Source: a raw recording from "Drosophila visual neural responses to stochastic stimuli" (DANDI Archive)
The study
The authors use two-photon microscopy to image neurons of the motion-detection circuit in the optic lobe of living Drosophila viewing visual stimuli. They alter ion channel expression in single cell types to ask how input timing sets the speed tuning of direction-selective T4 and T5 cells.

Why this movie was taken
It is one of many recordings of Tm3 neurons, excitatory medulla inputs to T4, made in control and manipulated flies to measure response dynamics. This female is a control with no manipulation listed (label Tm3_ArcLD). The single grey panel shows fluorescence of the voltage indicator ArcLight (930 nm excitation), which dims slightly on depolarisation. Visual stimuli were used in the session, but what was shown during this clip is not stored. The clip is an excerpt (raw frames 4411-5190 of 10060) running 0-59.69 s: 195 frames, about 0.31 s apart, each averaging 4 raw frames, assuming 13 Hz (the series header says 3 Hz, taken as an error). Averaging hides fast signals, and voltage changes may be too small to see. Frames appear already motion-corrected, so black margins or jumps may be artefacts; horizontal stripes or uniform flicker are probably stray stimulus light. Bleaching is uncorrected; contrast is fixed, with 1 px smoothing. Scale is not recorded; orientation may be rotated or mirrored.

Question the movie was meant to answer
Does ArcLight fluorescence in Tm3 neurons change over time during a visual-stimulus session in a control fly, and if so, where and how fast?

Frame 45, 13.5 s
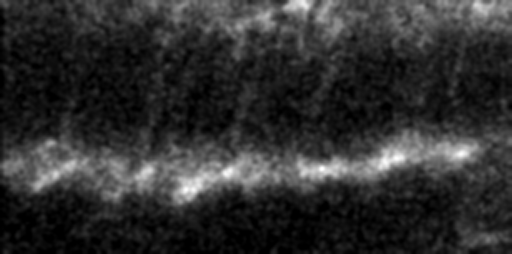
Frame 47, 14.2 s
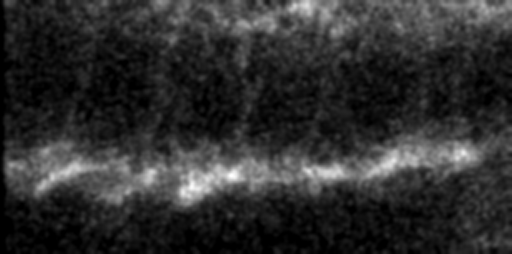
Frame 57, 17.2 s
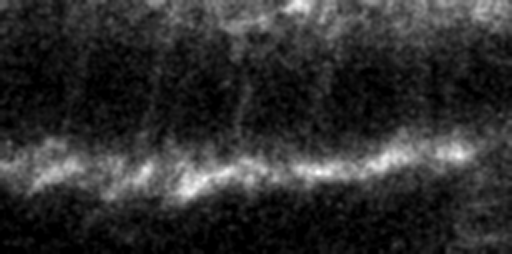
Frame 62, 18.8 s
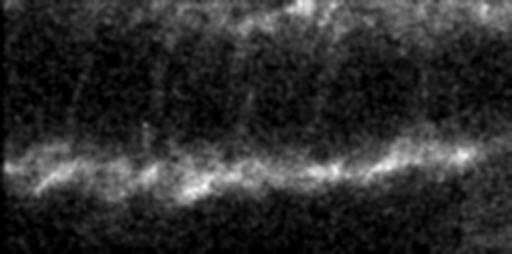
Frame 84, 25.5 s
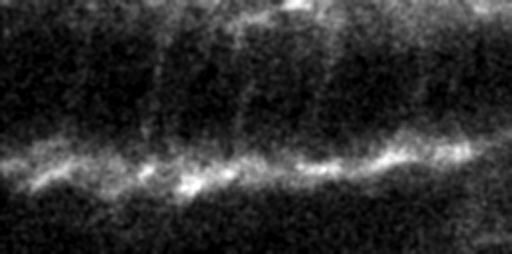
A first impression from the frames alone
Tm3 arbors dim briefly together about every 10 s. Seen: M9-M10 loses about 5-10% of its ArcLight signal for one or two 0.3 s frames near 8.3, 18.8, 28.0, 38.5, 48.3 and 58.5 s. The outer-medulla arbors fall about 2-8%, and arbor outlines stay in place at most dips. Established: ArcLight dims on depolarisation and Tm3 responds transiently to ON steps. Inference: a wide-field ON step repeated every 10 s would depolarise the whole population this way. The dip at 18.8 s is weak alone, the stimulus is not stored, and the 10 s depends on the assumed 13 Hz. Other controls also tend to dim at these clip times although their excerpts start elsewhere, so a recording artefact remains a serious rival.

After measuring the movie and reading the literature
Fly Tm3 neurons dim when flickering light stops
In one fly, voltage-dye signal from a sheet of motion-pathway neurons fell by 4-9% for about a third of a second at five of six moments when flickering light seems to have stopped, probably a brief shared depolarisation, though the stimulus record needed to prove it is missing.

What could not be tested comes first. There is no stimulus log and no voltage-insensitive marker, so neither cause nor mechanism is proven, and the finding did not repeat in most controls.

Tm3 cells carry brightening signals into the fly's ON motion pathway, and ArcLight dims when a cell depolarises. Five of the six listed dips are clear in the M9-M10 layer, at -6 to -10%; the one at 18.8 s is not above noise. Cell-free pixels supply a clock the first reader did not have: about 5 s of whole-frame flicker, then about 5 s of quiet, repeating every 9.97 s. This is probably stray stimulus light.

Five of six flicker ends are followed one 0.31 s frame later by a 4-9% drop, -6.1% on average; no shuffle in 3000 matched it. Eight M9-M10 segments, the outer arbors and the axons all fall, while dark pixels lose one or two units. Motion and focus measures predict only -0.6%, and the drop stays at -5.6% after removing them. Some sideways shift is present, and axial movement or a small gain drop remains possible: dark pixels are slightly lower in all six trials.

During flicker, arbors dim when stray light brightens (r=-0.41; -0.27 after motion regression), opposite to light leak and right for an ON cell. So the dye seems to report light in this fly.

Repeats are weak. The slowpoke-RNAi fly dips 2.1% (p about 0.017 corrected). One other control dips 2.0% but fails correction, and its relation to light fades after motion regression. Three controls show nothing. I therefore claim the event for one fly.

The first reader's ON step every 10 s must be narrowed. The cycle is flicker and quiet, and the surest dimming marks flicker end. A dark gap before grey would make this an ordinary ON response. A rebound when contrast stops would be more novel: a linear fit to stray light predicts no dip there, but 0.31 s averaging is too coarse to decide. Several other deep frames fall near flicker onset, which argues against anything special about offset.

Averaging could blur a dip but should not create one at flicker end. The nearest paper opened, PMC8891015, shows by patch recording that Tm3 voltage follows luminance. What is left as new is a population response at flicker end, in one fly. The source paper and the key adaptation paper could not be opened, and the record gives no stimulus timing. Raw 13 Hz frames with the stimulus log would decide it.

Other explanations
1. ON step at the transition (for example a brief dark gap, then grey): about 42%. For: Tm3 is an ON cell; cell-free light at +0 is below quiet level here (-1.8 units, mostly two trials) and in 15983028 (-2.4). Against: 15983028 has no arbor dip, and two trials here with little darkening (-0.9) still dip 7-8%.
2. Rebound or release when contrast stops: about 28%. For: a lagged linear fit to stray light predicts +0.8% at +1 where -6.6% is seen. Against: regressor averaged over 0.31 s; its lag-0 weight is inflated by background subtraction; deep frames also gather near flicker onset.
3. Axial brain movement when the stimulus changes: about 18%. For: x shift +1.1 px, centroid -0.36 px and similarity -0.002 (SD 0.001) at the dip; this movie is the most mobile sideways. Against: motion and focus terms predict only -0.6% there, and 29 non-offset frames with similar x shift average 0.0%; band width within noise. These proxies cannot fully exclude axial motion.
4. Laser or detector gain drop: about 10%. For: dark pixels are lower in all six trials, and a gain drop of 6% would be about 4 of 63 units. Against: measured dark loss is only 1-2 units, outer arbors and segments fall unequally, and timing follows flicker end. The dark offset is unknown, so this is not excluded.
5. Chance: about 2% for this movie; much higher for the two repeats.

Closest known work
Nearest opened: PMC8891015 (passages). Patch recordings show Tm3 membrane potential positively correlated with luminance under white noise. Same: Tm3 depolarises to brightening. Differs: no response at noise end in the passages read. What is left as new is only a population dip at the end of flicker bouts, in one fly.
PMC8967382 (passages): lamina inputs; cites Matulis et al. 2020 for near-instant strong contrast adaptation in Mi1. Not Tm3, not flicker offset. Matulis 2020 itself was not read (a guessed id failed).
PMC8371135 (passages): ternary noise and flashes in Tm9, calcium imaging.
PMC13211874 (passages): ternary noise in Mi1 and C2/C3; no Tm3 offset response in passages returned.
PMC9474608 (source): could not be opened.

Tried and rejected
Fixed clip-time artefact: flicker-end phase differs between movies (8.0, 3.5, 2.5, 7.2, 7.3, 1.6 s); shared dip times partly reflect shared phase. Additive stray light: wrong sign and too small. In-plane motion and focus: regression leaves -5.6%. Same noise ending on each bout: dark traces do not correlate across bouts (mean r -0.11), though averaging could hide repeats. Linear response to the last light level: predicted +0.8%. My first fold over 0-0.6 s gave only p=0.04 for the main movie, because it mixed dip frames with the frame before and its null kept whole-period shifts; per-trial tests replaced it. Claim dropped: that dips go with visual encoding across controls (at best 2 of 2 against 0 of 3). Positive lag-0 correlations in 15982534 and 15983132 (0.63, 0.57) are put down to stray light added to dim arbors, which is inference.

Could processing make it? Averaging four frames can dilute and mistime a dip but should not make one at flicker end; motion correction leaves residual shifts, tested above; the fixed contrast was inverted and only 0.02% of pixels saturate; excerpting limits it to six events. The 2D image cannot rule out axial movement.

